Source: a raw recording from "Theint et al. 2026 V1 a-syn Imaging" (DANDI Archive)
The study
Lewy body dementias involve alpha-synuclein aggregates in cortical neurons and impaired visual perception. The authors injected primary visual cortex (V1) of Thy1-jRGECO1a mice with alpha-synuclein pre-formed fibrils, which seed aggregates, or a control solution, then imaged the awake mice through a cranial window over the following months.

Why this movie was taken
It is one of many recordings collected to measure spontaneous and visually evoked activity. Here the head-fixed mouse faces a black screen, 5 months after injection; no grating is shown. The file does not say whether it received fibrils or control. Upper layers of V1; exact depth not stated. The red calcium indicator jRGECO1a brightens in neurons and their processes when they fire; aggregates are not reported. Left: fluorescence, fixed contrast. Right: same field, dF/F above each pixel's 30th percentile in this clip, black 0% to white +60%, smoothed; faint flickering grain is photon noise. Pixels 1.1 µm; each panel about 410 µm wide. The 59.6 s excerpt has 150 frames, 0.4 s apart, each averaging four raw 10 Hz frames, so fast events are blurred. Frames were rigidly aligned; motion in depth and bleaching are uncorrected. The clip was not chosen for its content.

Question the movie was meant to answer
What spontaneous activity, if any, occurs in this field, where and when?

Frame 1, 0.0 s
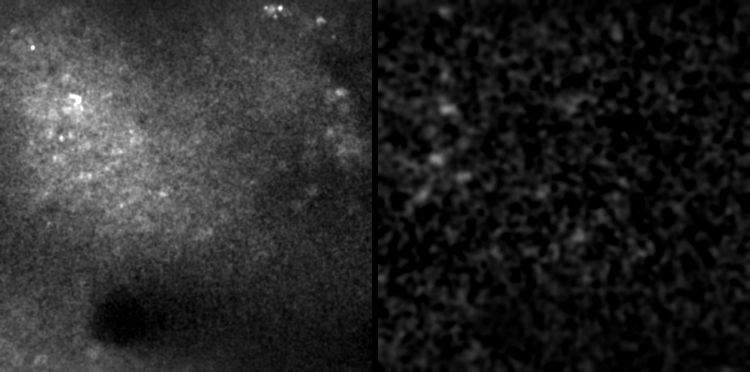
The excitatory network in the upper layers of this awake mouse's primary visual cortex is mostly quiet at the start. Thy1 drives jRGECO1a mainly in pyramidal neurons, where spikes open voltage-gated calcium channels and the indicator brightens, then fades over hundreds of milliseconds. With only a black screen ahead, any firing should come from recurrent cortical drive, thalamic input and shifts in arousal or movement, so the recording asks which cells still fire, and whether together, five months after an injection of fibrils or control solution.

Resting fluorescence comes largely from a haze of unresolved dendrites and axons, strongest on one side of the field, with few distinct cell bodies. The compact bright grains within it may be indicator accumulated in lysosomes, known for red RGECO sensors, or lipofuscin; brightness alone does not mean firing. The dark patch, roughly 70 µm across, is probably a blood vessel or its shadow, since blood carries no indicator and absorbs light.

In dF/F, a few spots about 10–20 µm wide within the brighter neuropil stand modestly above the grain. They could be somata or dendrites with raised calcium, but small tissue movement beside bright grains could mimic this, so their time course must decide. No field-wide event is under way.

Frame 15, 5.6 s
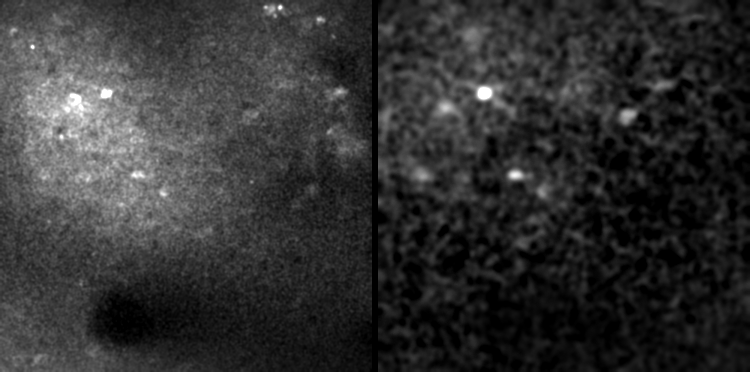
Individual neurons are firing in brief, scattered bouts, so the network is sparsely active rather than silent. The faint spots at the start are gone within about a second. A compact site in the brighter neuropil lights up at 1.2 s and two others at 2.0 s. One of these, an elongated structure roughly 15 by 9 µm, stays raised for over a second and is brightest at 3.2 s, about 40% above baseline, before fading. In Thy1-jRGECO1a lines the signal halves within 0.1–0.2 s (PMC6181368), so this plateau suggests continued spiking in one soma or thick dendrite. Different sites then brighten from 4.8 s.

By 5.6 s several are raised together. The strongest, about 13 µm wide, passes +60% where no bright grain sat before and seems to continue into a thin process. That suits a pyramidal soma in a spike burst, its calcium extending into a dendrite. Smaller spots could be weakly firing cells or dendrites cut in cross-section. The spot beside the persistent grains, already raised at 0 s, remains ambiguous.

Neuropil around the active cells is also brighter, by about 15%, perhaps from shared input reaching many fine processes. Isolated bright grains keep their contrast, so a depth shift is a poor explanation. One such moment cannot establish synchrony, and most of the field stays quiet.

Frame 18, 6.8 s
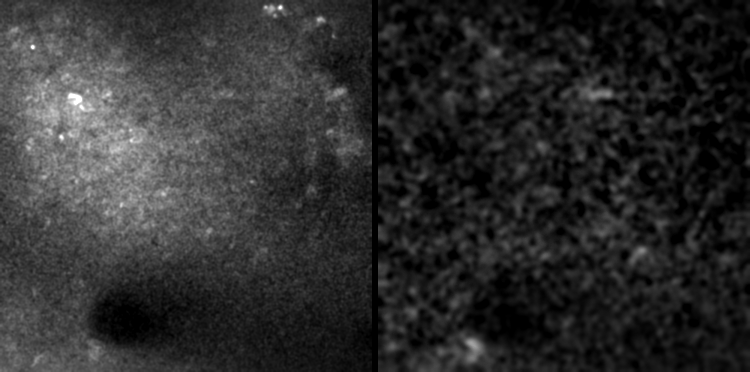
The active neurons wind down over about a second, and the network returns to sparse, low activity. They do not stop together. The cell near the field's far side and the elongated spot below the strongest soma have largely faded by 6.0 s. A small neighbour of that spot is still raised then, and the strongest soma remains about 80% above baseline, dropping to about 45% at 6.4 s and 25% at 6.8 s. Once spiking ends, pumps and exchangers clear calcium and jRGECO1a releases it, with a half-time of only 0.1–0.2 s in Thy1-jRGECO1a lines (PMC6181368). A signal that takes about 0.4 s to halve is slower than that, so this cell's firing probably tapered rather than stopped at 6.0 s. The staggered endings suggest bouts that overlapped without being tightly locked.

The neuropil rise around the active cells has shrunk from about 15% to 5%, consistent with shared input waning, while a weak rise lingers across the field. The persistent grains stay bright, which argues against a large depth shift.

By 6.8 s a faint streak, about 25 µm long, could be a dendrite in plane. Another weak spot beside the probable vessel could be a cell or vessel-related movement.

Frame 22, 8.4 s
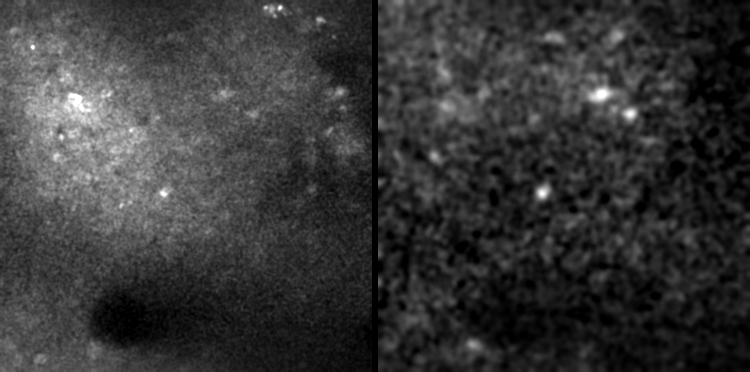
A second bout of firing is starting, with one neuron active before several others join it. The field is nearly silent at 7.2 s. By 8.0 s a compact site about 10 µm wide, probably a soma, has risen steeply by about 60% within the brighter neuropil while its surroundings stay quiet, and it is just as bright at 8.4 s. It sits where a spot lit up at 1.2 s, so the same cell has probably fired before. Two sites roughly 40 µm apart then jump within one frame. The larger coincides with the streak seen at 6.8 s, so that streak may have been a weakly active part of the same cell rather than a separate dendrite.

Neuropil across the upper field rises by about 13–15% at 8.4 s, as it did in the first bout, which suggests that shared input or arousal recruits scattered cells. Arousal is not recorded here. The outline of the persistent cluster changes slightly because sites touching it brighten, at 7.6 s for example, while isolated grains elsewhere keep their contrast. Tissue movement is therefore a weaker explanation for the rise than calcium entry. The spot beside the probable vessel stays weak and ambiguous.

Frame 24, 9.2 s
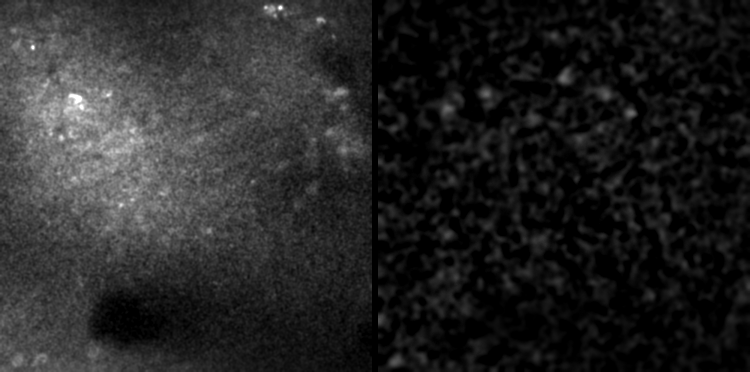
The second bout draws in more neurons at 8.8 s, then collapses within 0.4 s as their spiking stops together. At 8.8 s the pair stays strong, and a third compact site about 50 µm away rises from near baseline, so somata or large dendrites are joining one after another. Weaker sites also brighten around the persistent grains.

By 9.2 s the three strongest sites have fallen from about 70–90% to 20–30% above baseline. That is the pace expected once firing ends, since the signal halves in 0.1–0.2 s in Thy1-jRGECO1a lines (PMC6181368). The isolated first cell had already dropped to about a third of its signal by 8.8 s, so its burst probably ended before the others'.

The neuropil falls too, from about 12% above baseline to 1–2%, as if input to many fine processes were withdrawn at the same moment. The isolated grains and tissue texture look the same as before, and the vessel shadow is its usual size, so nothing here points to the mouse shifting the tissue. The shared ending of cells and neuropil suggests a brief common drive, though the source of that drive is not recorded.

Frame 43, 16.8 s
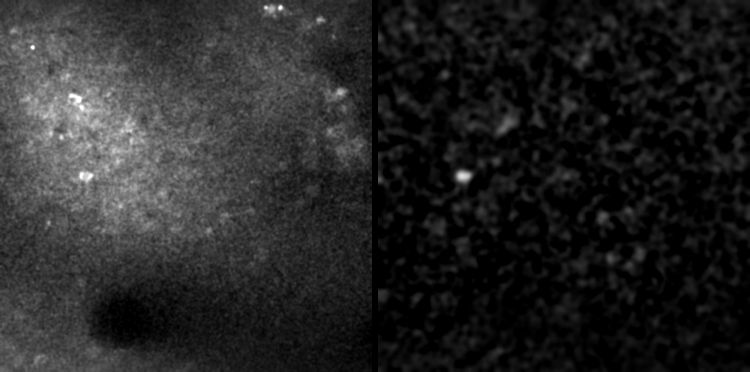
Individual cells keep firing one at a time after the bout, several of them cells seen before. The strongest soma of the first bout rises again to nearly 50% at 9.6–10.0 s, with a neighbour beside it. After a quiet frame, the isolated cell that opened the second bout fires strongly at 10.8 s and stays about 60% above baseline at 11.2 s, while the neuropil around it does not change. A lone rise in a still background, at the place where this cell fired before, is clear evidence of a single neuron spiking. A second site, about 90 µm away, reaches 40% at 11.2 s; both are weak by 11.6 s.

At 12.8–13.2 s a streak roughly 40 µm long brightens where one cell of the 8.4 s pair lies, so it may be that cell or its dendrite firing weakly.

After near silence at 15.6 s, the compact site raised at 11.2 s brightens again at 16.4 s and passes 50% at 16.8 s, probably a soma or thick dendrite in a spike burst. The grains do not change, which favours calcium entry over movement. A weaker elongated site brightens nearby, but no population bout accompanies it. Neuropil stays within a few percent of baseline through most of this stretch.

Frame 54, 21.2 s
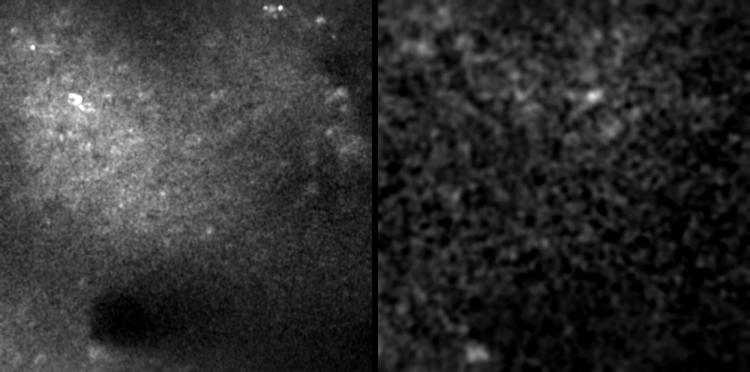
The network keeps firing in brief, small bouts. The strong site at 16.8 s drops from more than 50% to about 12% by 17.2 s and is gone by 17.6 s, so a short spike burst remains the best reading. As it fades, the strongest soma of the first bout, beside the persistent grains, fires again, holding about 30–45% above baseline from 17.2 to 18.4 s. A site across the field that joined both earlier bouts rises with it at 17.6–18.4 s. At 18.4 s several scattered sites are weakly raised, including an elongated one close to where one stood at 16.8 s, perhaps the same cell or dendrite firing again. Nearly all have faded by 19.2 s, and only weak spots follow.

At 21.2 s a compact site brightens with a thin oblique extension, as a soma or branch point with its dendrite might. It lies about 10 µm from a site raised at 18.4 s, so whether they are one cell is uncertain. Neuropil in the upper field is about 10% above baseline, and a spot appears beside the vessel shadow. The isolated grains and the tissue texture do not change, so shared input to many fine processes is a better explanation than motion.

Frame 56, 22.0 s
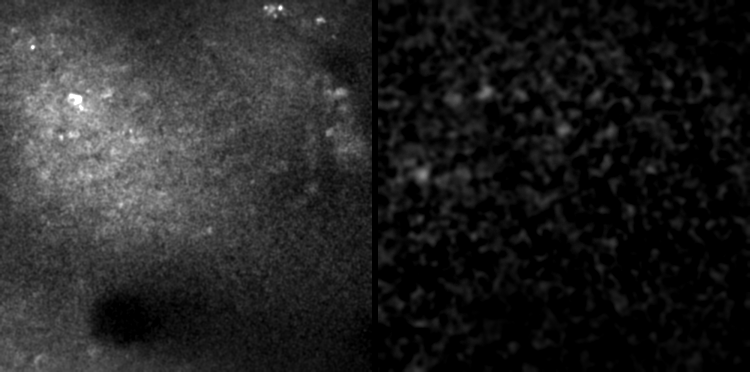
Two more neurons join the bout within 0.4 s, and the network then falls back toward quiet. At 21.6 s one is the strongest soma of the first bout, beside the persistent grains, firing again at about 50%; the other is a compact site more than 100 µm away within the brighter neuropil. The site from 21.2 s stays raised but dimmer. Both newcomers leave weak remnants at 22.0 s and the older site is almost gone, a staggered fade that suits separate short spike bursts.

The oblique extension disappears before its compact site does. A thin dendrite can clear calcium faster than a soma, because it has more membrane for its volume.

A diffuse rise about 45 µm wide surrounds the more distant newcomer, perhaps its own dendrites, out-of-focus signal or local input. Neuropil is also raised by about 10% more widely at 21.6 s, then drops to 2–3% by 22.0 s, within the time this indicator needs to release calcium. Isolated grains keep their contrast through the fall, so input to the local processes probably waned together with the cells. The spot beside the vessel shadow also vanishes and remains ambiguous.

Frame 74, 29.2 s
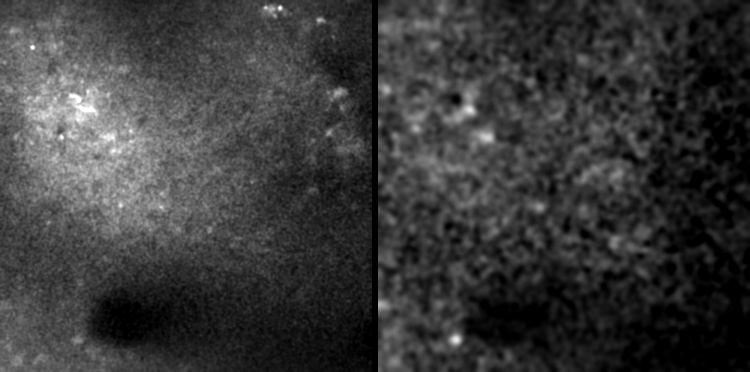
Two groups of neurons fire in this stretch, the second the strongest so far, and the neuropil then rises across the field. At 23.2–24.0 s one soma, its outline ring-like around a darker nucleus, peaks more than 50% above baseline, with two or three weaker sites. All fade by 24.8 s and a second of silence follows.

At 25.6 s two adjoining sites beside the grains light up, the right-hand one being the strongest soma of the first bout. A probable soma about 10 µm wide, more than 150 µm from the grains, joins at 26.4 s and more than doubles its fluorescence at 26.8 s, with raised neuropil nearby that may be its dendrites. The adjoining pair separate by 27.6 s: one falls silent while the other stays about 50–60% above baseline until 28.8 s, so they are probably two cells. The distant soma drops to about 20–30%, then fires again to 66% at 28.8 s. Plateaus this long outlast calcium clearance and imply continued spiking.

By 29.2 s those cells are fading and neuropil has jumped by 10–17% in one frame. The isolated grains keep their contrast, so a wave of shared input to fine processes is more likely than movement. A spot also appears beside the vessel, its nature unclear.

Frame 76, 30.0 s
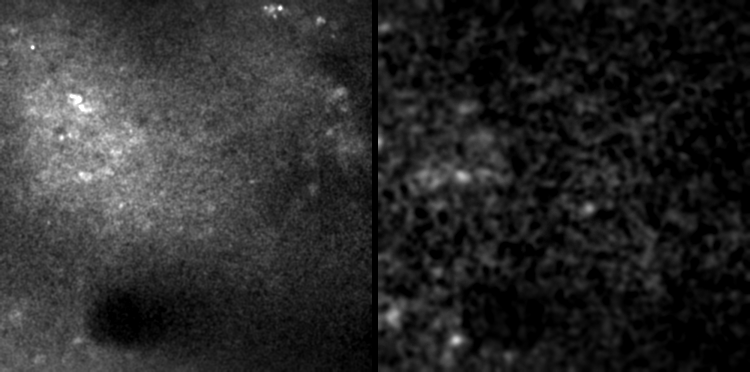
A few sites keep firing while the diffuse rise ends. The neuropil is still raised by 8–15% at 29.6 s, mainly on the side with stronger resting fluorescence, but drops to 3–8% by 30.0 s. The isolated grains keep their contrast throughout, so this fast, broad fall probably reflects waning input to many fine processes rather than a depth shift.

Below the grains, a compact site brightens at 29.6 s and fades to a diffuse patch, while another about 30 µm away becomes the brightest point of a 100 µm band by 30.0 s, close to 50% above baseline. It lies where a strong burst occurred at 16.8 s, so this is probably the same soma or dendrite firing again amid active neuropil.

A small distant site stays raised as the field darkens, which favours calcium. The site beside the vessel also persists, 55–65% above baseline for a second, although displacement of the vessel wall remains possible. A site touching the grains rises to about 40% at 29.6 s. It changes the outline of the cluster by its own brightening, so it is probably a neuron lying against the grains.

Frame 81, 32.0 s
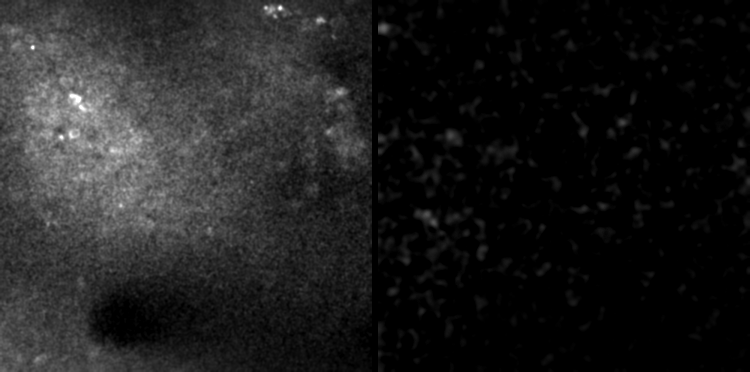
A small, loosely overlapping group of neurons fires around 31 s, and then activity falls almost to nothing. The 100 µm band is gone by 30.4 s. The distant site disappears too, but returns in the same place at 30.8 s, peaks above 50% at 31.2 s and fades at 31.6 s, which fits one cell or dendrite bursting again. A site at the field's upper border follows a similar course and peaks near 70%. With no persistent grain at either place, calcium entry is the better reading for both.

The site touching the grains also peaks at 31.2 s. Another about 30 µm away brightens at 31.6 s, with a ring-like outline as of a soma with an indicator-poor nucleus. It is in the place of the soma that fired at 23.6 s, so this is probably the same neuron bursting again, just after its neighbour.

Haze rises by about 5–9% with the group, suggesting shared input. By 32.0 s the whole neuropil has darkened to a few percent below baseline, while the isolated grains keep their contrast; ongoing input to the local processes has probably lapsed along with the firing. The site beside the vessel fades by 31.6 s, its cause still unclear.

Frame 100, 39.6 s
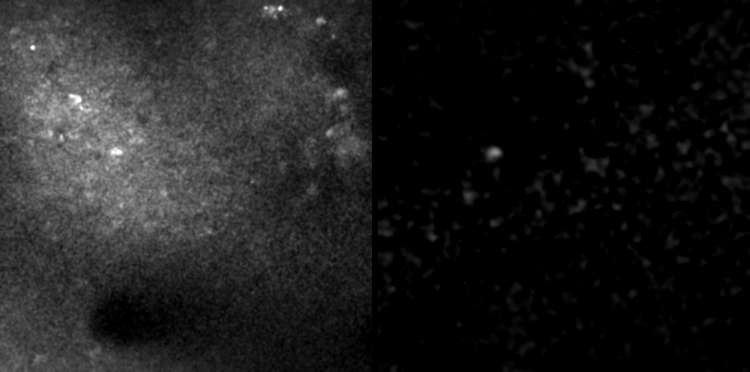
After a quiet second, two neighbouring neurons beside the grains fire in turn, and then the network is nearly silent until one site fires alone at 39.6 s. The ring-like soma flickers at 33.6 s. The site touching the grains rises to about 40% at 34.4–34.8 s and stops by 35.2 s, just as the ring-like soma reaches 50%. Both are near baseline by 36.0 s. The ring outline brightens and fades while the small grain beside it stays constant, so this is calcium in a soma around a dark nucleus, not a structure drifting into focus. A few weaker sites accompany the pair, but there is no population bout.

Broad neuropil rises of a few percent at 34.4 and 38.4 s subside by the next views and bring no clear group of active cells.

At 39.6 s an elongated structure about 13 µm long brightens by 35% while the neuropil around it dims by several percent. It occupies the place that stayed active from 2.0 to 3.2 s, so the same soma or thick dendrite has probably fired again. A rise against a falling background, with the isolated grains constant, suits a spike burst without population recruitment.

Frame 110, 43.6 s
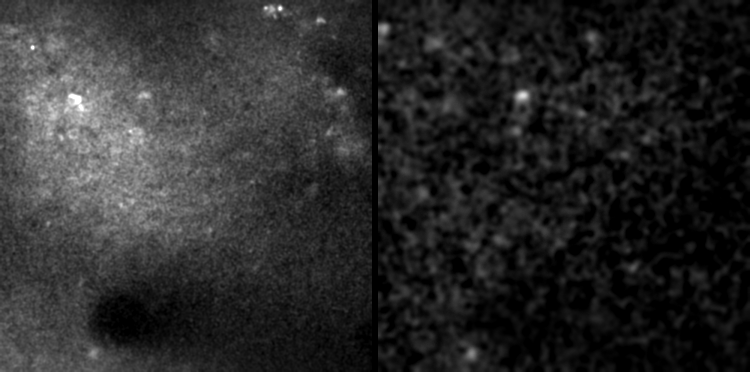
Neurons fire one after another in brief bursts, with little sign of a shared population event. The 39.6 s site is gone by 40.0 s, a drop that fits this indicator's fast decay, as the field reaches one of its darkest moments. A different compact site, about 45 µm away, is weakly raised at 40.4 s, holds near 40% at 40.8–41.2 s and is almost gone by 41.6 s. It is where bursts occurred at 16.8 and 30.0 s, so one cell or dendrite is probably firing repeatedly.

At 42.8 s, a patch of neuropil roughly 60 µm wide brightens around a compact spot, far from the persistent grains, and subsides by 43.6 s. It could be one neuron with its dendrites, or local input to many fine processes. A new site about 12–15 µm wide within the brighter neuropil is strongest at 43.6 s, nearly 60% above baseline, probably a spiking soma or thick dendrite.

The broad haze at 41.2–41.6 s subsides by 42.4 s and returns by 43.6 s. The grains keep their shape and contrast, so neuropil calcium rising and falling is more likely than movement. A spot at the vessel's edge stays raised from 42.8 to 43.6 s, but vessel-related displacement remains possible.

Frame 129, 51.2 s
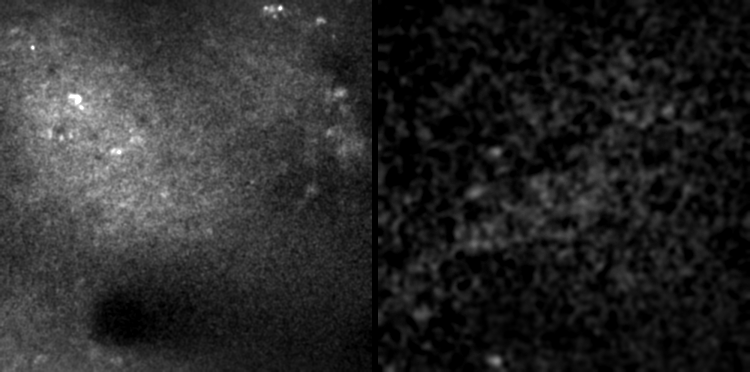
The burst ends and the network becomes quiet but not silent, until a wider rise around 50–51 s brings several sites with it. The strongest soma or dendrite at 43.6 s falls by more than half at 44.0 s and to about 13% by 44.8 s. Other sites near the grains rise at 44.0 s. A site about 100 µm away in the upper field is still visible at 44.8 s and absent by 46.0 s.

At 48.0–48.4 s three small sites fire while the rest stays still, one of them the neuron touching the grains, at about 33%. By 48.8 s the neuropil is a few percent below baseline.

At 50.4–50.8 s neuropil rises by 6–10% and scattered cells join, including the pair that led the second bout, each about 30–40% above baseline. A vessel-edge site, about 25–30 µm from the earlier one, becomes the brightest local rise at 50.8 s, though displacement there cannot be excluded. The isolated grains stay constant, which favours shared input over movement. The straight lower edge of the neuropil band follows the border of the dim vessel shadow, so its shape says little. At 51.2 s the elongated site of 2.0–3.2 and 39.6 s brightens again as the neuropil begins to fall.

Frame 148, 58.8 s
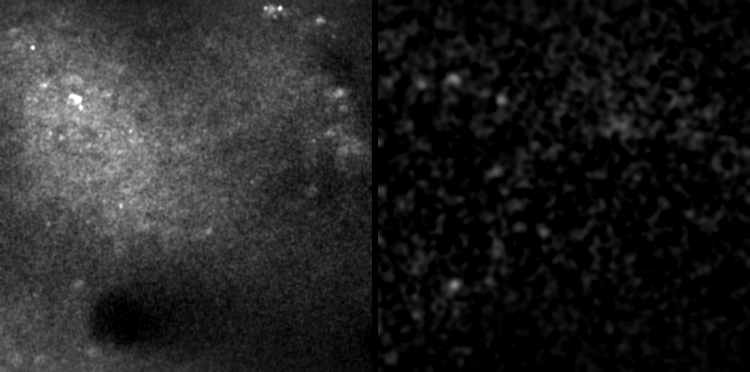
Scattered neurons keep firing in short bouts as the clip nears its end, without a clear field-wide event. At 52.4 s one compact site fires far from the persistent grains, and at 52.8 s others join it, including a far cell of the second bout at about 40%, as neuropil rises by 7–9%. Most have faded by 53.6 s.

A second small group forms at 54.4–55.6 s. The strongest soma of the first bout holds about 25–40% above baseline for over a second, and the ring-like soma reaches 42% at 54.8 s, both in their earlier places. Haze of 4–8% accompanies them. At 56.4 s other sites stand out. The strongest also brightens in raw fluorescence, and one near the grains has a short tail, as a soma or dendrite might. Near silence follows at 57.6 s.

By 58.8 s the former tailed site brightens again, as does the site just beyond the grains seen at 53.6 s. The isolated grains keep their contrast, so recurrence in place suits cells bursting repeatedly. The spot near the vessel shadow is a faint grain that brightens, and stays uncertain.

Overall, this field shows sparse, mostly asynchronous activity, which alone cannot reveal whether fibrils were injected.

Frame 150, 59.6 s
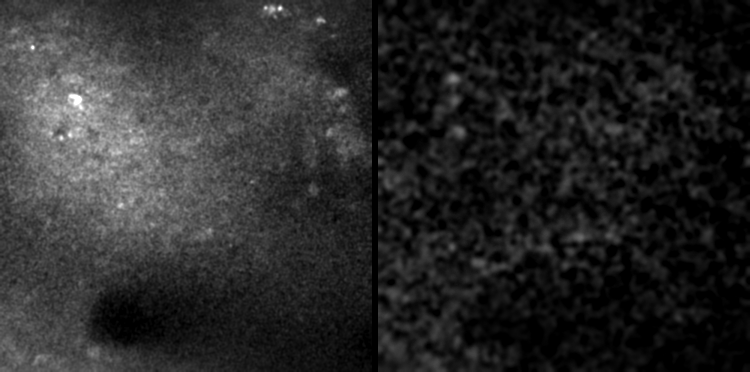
The last bursts end within 0.4 s, and the network closes the clip with little identifiable firing. The scattered sites raised at 58.8 s lose most of their signal by 59.2 s, at the pace expected when spiking stops and calcium is cleared. The spot near the vessel shadow dims too but is still faintly visible, as a weak persistent grain would be.

A rise of about 4–5% spreads through the neuropil at the same time and persists at 59.6 s. The texture and the isolated grains do not change, so shared input raising calcium in many fine processes is the more likely cause, although it recruits no clear group of cells here.

The site about 20–25 µm from the brightest grains drops almost to baseline at 59.2 s and returns dimly at 59.6 s, in the place where it rose at 53.6 and 58.8 s. Short, repeated bursts in one cell would look like this, but the rise is weak. Another faint spot lies on the edge of the ring-like soma that fired earlier. It is too close to the noise to count as firing.

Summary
Pyramidal neurons in upper V1 take calcium in through voltage-gated channels when they spike, so jRGECO1a brightens, then fades as calcium is cleared. In this minute the network was mostly quiet, with brief activity at scattered compact sites about 9–13 µm wide, probably somata or thick dendrites. Several sites were raised together near 5.6, 8.0–8.8, 21.2–21.6, 25.6–27.2, around 31, 50.4–50.8 and 52.8–55.6 s, with staggered endings. Between these, single cells fired alone, most clearly at 10.8–11.2 and 16.8 s, and two neighbours fired in turn at 34.4–35.2 s. The clip closed nearly silent.

Many sites fired repeatedly in the same place. The strongest soma of the first bout was active again at 9.6–10.0, 17.2–18.4, 21.6, 25.6–27.2 and 54.4–55.6 s. A ring-like soma fired at 23.6, 31.6, 35.2 and 54.8 s.

Neuropil rose and fell by roughly 5–17%, tending to be higher when more sites were active (correlation about 0.4). Isolated bright grains kept their contrast within about 15%, with no link to the haze; in another mouse's recording with obvious displacement it fell to a third. Much of the haze is therefore probably calcium in fine processes, although small depth shifts cannot be excluded.

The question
The movie answers partly. Spontaneous activity occurs as sparse bursts lasting from less than half a second to about three seconds, mostly within or near the brighter neuropil, with a few sites farther away. The best evidence is the lone cell at 10.8–11.2 s, over 55% above baseline while its surroundings did not change; its recurrence at the place active at 1.2 and 8.0–8.4 s; and the distant soma that peaked at 26.8 s and fired again at 28.8 s in a darkened field. No event recruits most cells, but neuropil rises broadly at 8.4 and 29.2 s. Sites at the vessel's edge remain ambiguous. Spike rates and cell counts cannot be settled, nor can the injection be inferred.

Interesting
1. Small groups overlap loosely, often while neuropil is raised, with quiet gaps between them. Arousal or local input might briefly raise excitability. In V1 of other mice, neuropil fluctuations are shared over at least 200 µm, more than those of cells (PMC5519560). Confidence is moderate, because neither arousal nor depth was recorded. Pupil and running records with a calcium-independent reference fluorophore could test this.

2. A few sites carry much of the activity: one is raised at 11.2, 16.4–16.8, 30.0 and 40.8–41.2 s, and an elongated one at 2.0–3.2, 39.6 and 51.2–51.6 s. This suggests a small set of repeatedly bursting cells in a quieter population. Confidence is moderate, since a minute is short. Longer recordings would show whether the same cells stay more active.

3. Persistent bright grains share the field with few distinct resting somata. Lysosomal indicator is known in Thy1-jRGECO1a lines (PMC6181368); lipofuscin is another possibility. They could reflect expression, age or cell stress. Their persistence is clear, but their identity is uncertain. Emission spectra or lifetime imaging, then LAMP1 staining of the same tissue, could identify them; comparison with fibril- and control-injected mice would test any link to treatment.

